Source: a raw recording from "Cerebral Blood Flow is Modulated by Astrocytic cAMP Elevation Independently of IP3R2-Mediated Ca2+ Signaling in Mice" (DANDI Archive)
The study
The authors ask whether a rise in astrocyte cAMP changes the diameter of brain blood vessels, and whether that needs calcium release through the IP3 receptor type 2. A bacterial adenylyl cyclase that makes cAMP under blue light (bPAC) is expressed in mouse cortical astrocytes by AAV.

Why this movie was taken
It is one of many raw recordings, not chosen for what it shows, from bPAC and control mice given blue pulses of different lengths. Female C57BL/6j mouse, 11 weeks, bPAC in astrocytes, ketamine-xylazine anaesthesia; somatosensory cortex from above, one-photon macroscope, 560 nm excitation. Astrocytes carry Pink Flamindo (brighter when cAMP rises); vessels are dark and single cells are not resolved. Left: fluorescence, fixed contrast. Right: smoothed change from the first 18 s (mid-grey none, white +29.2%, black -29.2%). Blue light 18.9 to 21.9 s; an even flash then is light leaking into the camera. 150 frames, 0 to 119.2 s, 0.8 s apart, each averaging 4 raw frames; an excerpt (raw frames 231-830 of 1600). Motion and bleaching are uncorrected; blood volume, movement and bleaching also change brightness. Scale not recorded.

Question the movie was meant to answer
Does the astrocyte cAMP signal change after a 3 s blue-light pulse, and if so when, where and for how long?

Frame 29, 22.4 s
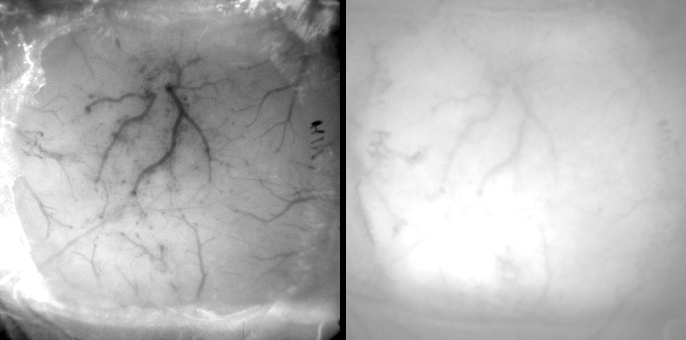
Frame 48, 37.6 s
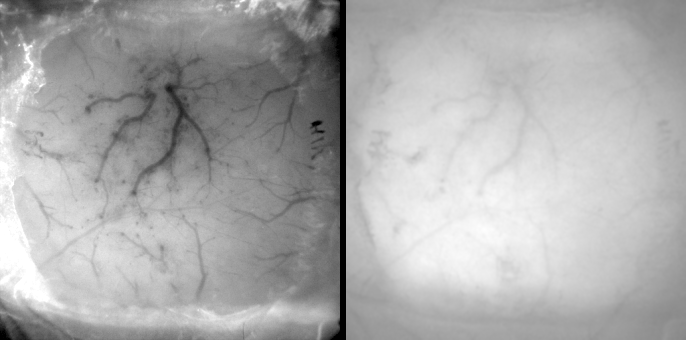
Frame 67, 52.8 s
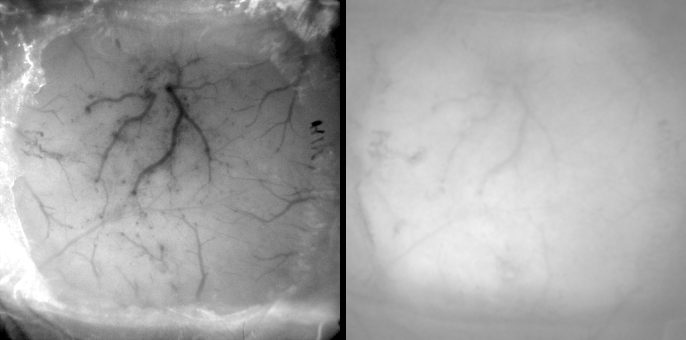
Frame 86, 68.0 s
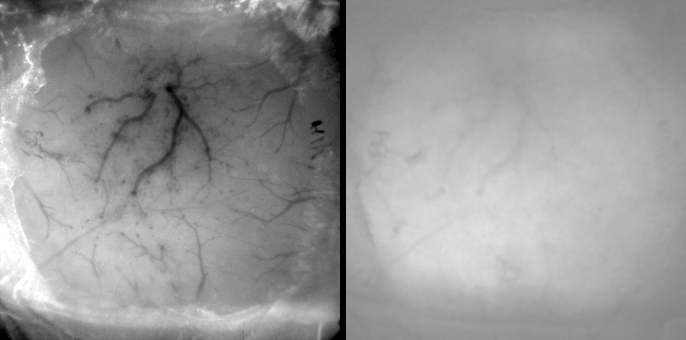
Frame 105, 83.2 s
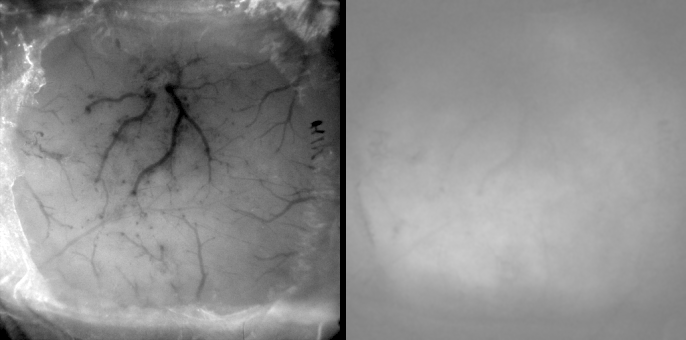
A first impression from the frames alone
Light dose sets response duration rather than height, so recovery delay may act as a clock for the hidden cAMP peak. Frames show a near-plateau at 22.4-37.6 s, then a steepening fall. The notes report that a 1 s pulse reached about the same height but halved about 16 s sooner. Inference: if cAMP made scales with pulse length and is cleared exponentially, a threefold dose difference delayed by 16 s gives a clearance time constant of 16/ln 3, about 15 s. A simple one-site sensor with that constant and a 28% ceiling would have a maximum slope near 0.5% per second, close to the roughly 0.4% per second seen in the strongest region. The 54 s half-time would then imply a peak tens of times above the sensor's half-maximal level, so even 1 s may be far above physiological cAMP. The lack of any climb after light-off also fits saturation, because bPAC output is known to outlast the light.

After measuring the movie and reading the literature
Longer light lengthens, not heightens, the astrocyte signal
In the one mouse where it could be compared, a blue-light pulse three times longer gave the brain's astrocyte cAMP signal about the same peak but a longer life, and the fading was about 1.7 times slower rather than just starting later, so the delay is not a reliable clock for hidden cAMP.

What could not be tested comes first. The log-dose line needs several pulse lengths; only one mouse had two. No sensor ceiling, blood correction or trial order was available. The test that could be run went against the proposed clock.

Seen: astrocytes carrying a light-driven cyclase were lit for 1 s or 3 s in the same mouse (1 pair, one trial each). Peaks were 23.4 and 22.3%; half-recovery came at 43 and 58 s after light onset. Half-recovery was later in 598 of 598 blocks, but at 90% of peak the longer pulse was later in only 206, because its signal falls at once while the 1 s signal still climbs. Two of two other bPAC mice given 3 s halve at 58.1 and 56.5 s; two of two controls show no sustained rise.

Inferred: a readout near its ceiling turns extra light into duration (about 70%). Against it, peak height still varies across the field with blue leak (rho 0.52) and the 3 s trace has no flat top.

The stronger claim was that a delay of 16 s gives a clearance constant of about 15 s, and so the hidden peak. If loss depends only on the current cAMP and the sensor is one-site (Hill 1.01), the 3 s curve must be the 1 s curve delayed, equally steep. Instead the delay grows from 4.3 s at 80% to 23.7 s at 20% of peak, and the 1 s fall is steeper in 598 of 598 blocks, by a median 1.67. A stretch beats a delay in 100 of 100 sampled blocks, with one more free parameter. The result survives five drift assumptions, removal of clipped blocks and use of the other panel. A synthetic delay was recovered. Fits give about 11 and 20 s, so 15 s averages two unequal decays, and the implied peak is not reliable.

In the clock's favour, brighter-lit blocks recover later, with slopes of 16 and 21 s per log unit, and delays are similar across leak quartiles. But leak is a proxy, the slopes differ, and a linear relation fits nearly as well.

Averaging over 0.8 s cannot create this; the excerpt does end before the 3 s signal settles, which loosens its fitted constant. Why the fall is slower is untested: lingering cyclase, changed clearance, blood absorption, a spread of clearance rates or trial order (the 3 s baseline is 11% dimmer).

Nearest known work: the sensor's own paper reports that amplitude and duration follow bPAC light duration; a later one shows saturation and extended recovery; the theory exists. What is left is an in vivo case in one mouse, and a caution: do not read recovery delay as peak cAMP unless decays superimpose after a shift. The source paper could not be read.

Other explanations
None of these causes was tested directly; likelihoods are for the cause of the slower fall and may overlap.
(a) Cyclase off-kinetics, or a PDE or substrate state that changes with dose. For: slower fall in 598 of 598 blocks. Against: no independent measure; one pair. About 35%.
(b) Blood absorption. For: a vessel proxy rises from 2.58 to 3.35 (3 s) and from 2.78 to 3.38 (1 s), and returns later with 3 s. Against: the proxy also rises if tissue brightens over a fixed haze. About 25%, contribution likely.
(c) Trial order, bleaching, anaesthesia drift. For: baseline 11% lower with 3 s, one trial per dose, order unknown. Against: both other 3 s mice are equally slow; linear drift of 0-0.04%/s, even unequal between movies, leaves the slope ratio at 1.6-1.8. About 20%.
(d) A spread of clearance constants among cells and depths. For: T3 = 6.3 + 1.23 x T1, r 0.98. Against: lognormal mixtures left rms 0.69-1.20, but the freer fit ended at its bounds, so only the simple form is excluded. About 15%.
(e) Zero-order clearance alone. Against: shared Michaelis-Menten fit rms 1.01, although its parameters reached a bound; half-time rose about 1.35-fold for 3-fold light; it too predicts a pure delay. About 5%.
(f) Flash or sensor photoactivation. Against: 0 of 2 controls show a sustained rise. Below 3%.
(g) Processing. Four-frame averaging (0.8 s) and smoothing are far too short to make a 16 s delay or a 1.7-fold slope change. Display clipping does not (492 unclipped blocks agree). The excerpt starts at raw frame 231 and ends at 119 s, before the 3 s signal settles, so its end level, and hence the fitted tau, is uncertain. Below 5% as the cause.

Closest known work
Nearest: PMC5544736 (opened): Pink Flamindo with bPAC in HeLa cells; 'the peak amplitude and duration of responses were dependent on the duration of the blue light'. Same sensor and enzyme, same duration effect; differs in that amplitude also depended on pulse length, and in cell type.
PMC13360413 (opened): Epac_red4 with bPAC-F198Y in HEK cells; response plateaus above 50% laser intensity; saturating pulses give a plateau and 'extended recovery', about 400 s. Against a contrast: a brief pulse without IBMX is also described as recovering within about 400 s. Culture, another sensor.
PMC8522238 (opened): longer light gave larger and longer-lasting cAMP currents in neurons.
PMC2543107 (opened): theory of dose-to-duration encoding and signalling beyond saturation in yeast.
Left as new: only the same-animal in vivo astrocyte comparison, and that the two decays do not superimpose after a delay (1 pair).

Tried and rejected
- Pure delay, delay plus amplitude, delay plus amplitude plus offset (rms 2.84, 0.70-0.78, 0.50-0.56).
- My first stretch fit (1.64-fold) ended at the edge of its search grid. Redone with a wide grid: 1.7-fold with amplitude free, 1.9-fold with offset free. The stretch size is therefore loosely fixed, about 1.7-1.9, and it includes a -13 to -20 s offset.
- Shared-tau fits first had an offset at its bound; with wide bounds still poor, rms 1.16.
- Michaelis-Menten and lognormal-tau mixtures: poor, but some parameters at bounds.
- Frames are correlated in time, so AIC values in checks are not used as evidence.
- The 1 s movie's own leak map: no clean frame pair (r 0.08); only the 3 s map was used.
- Vessel proxy cannot separate dilation from contrast.
- Control 3 s movie: its flash falls inside the baseline window, so its baseline reads about -2%; before and after are level.
- Two scripts crashed and were redone.

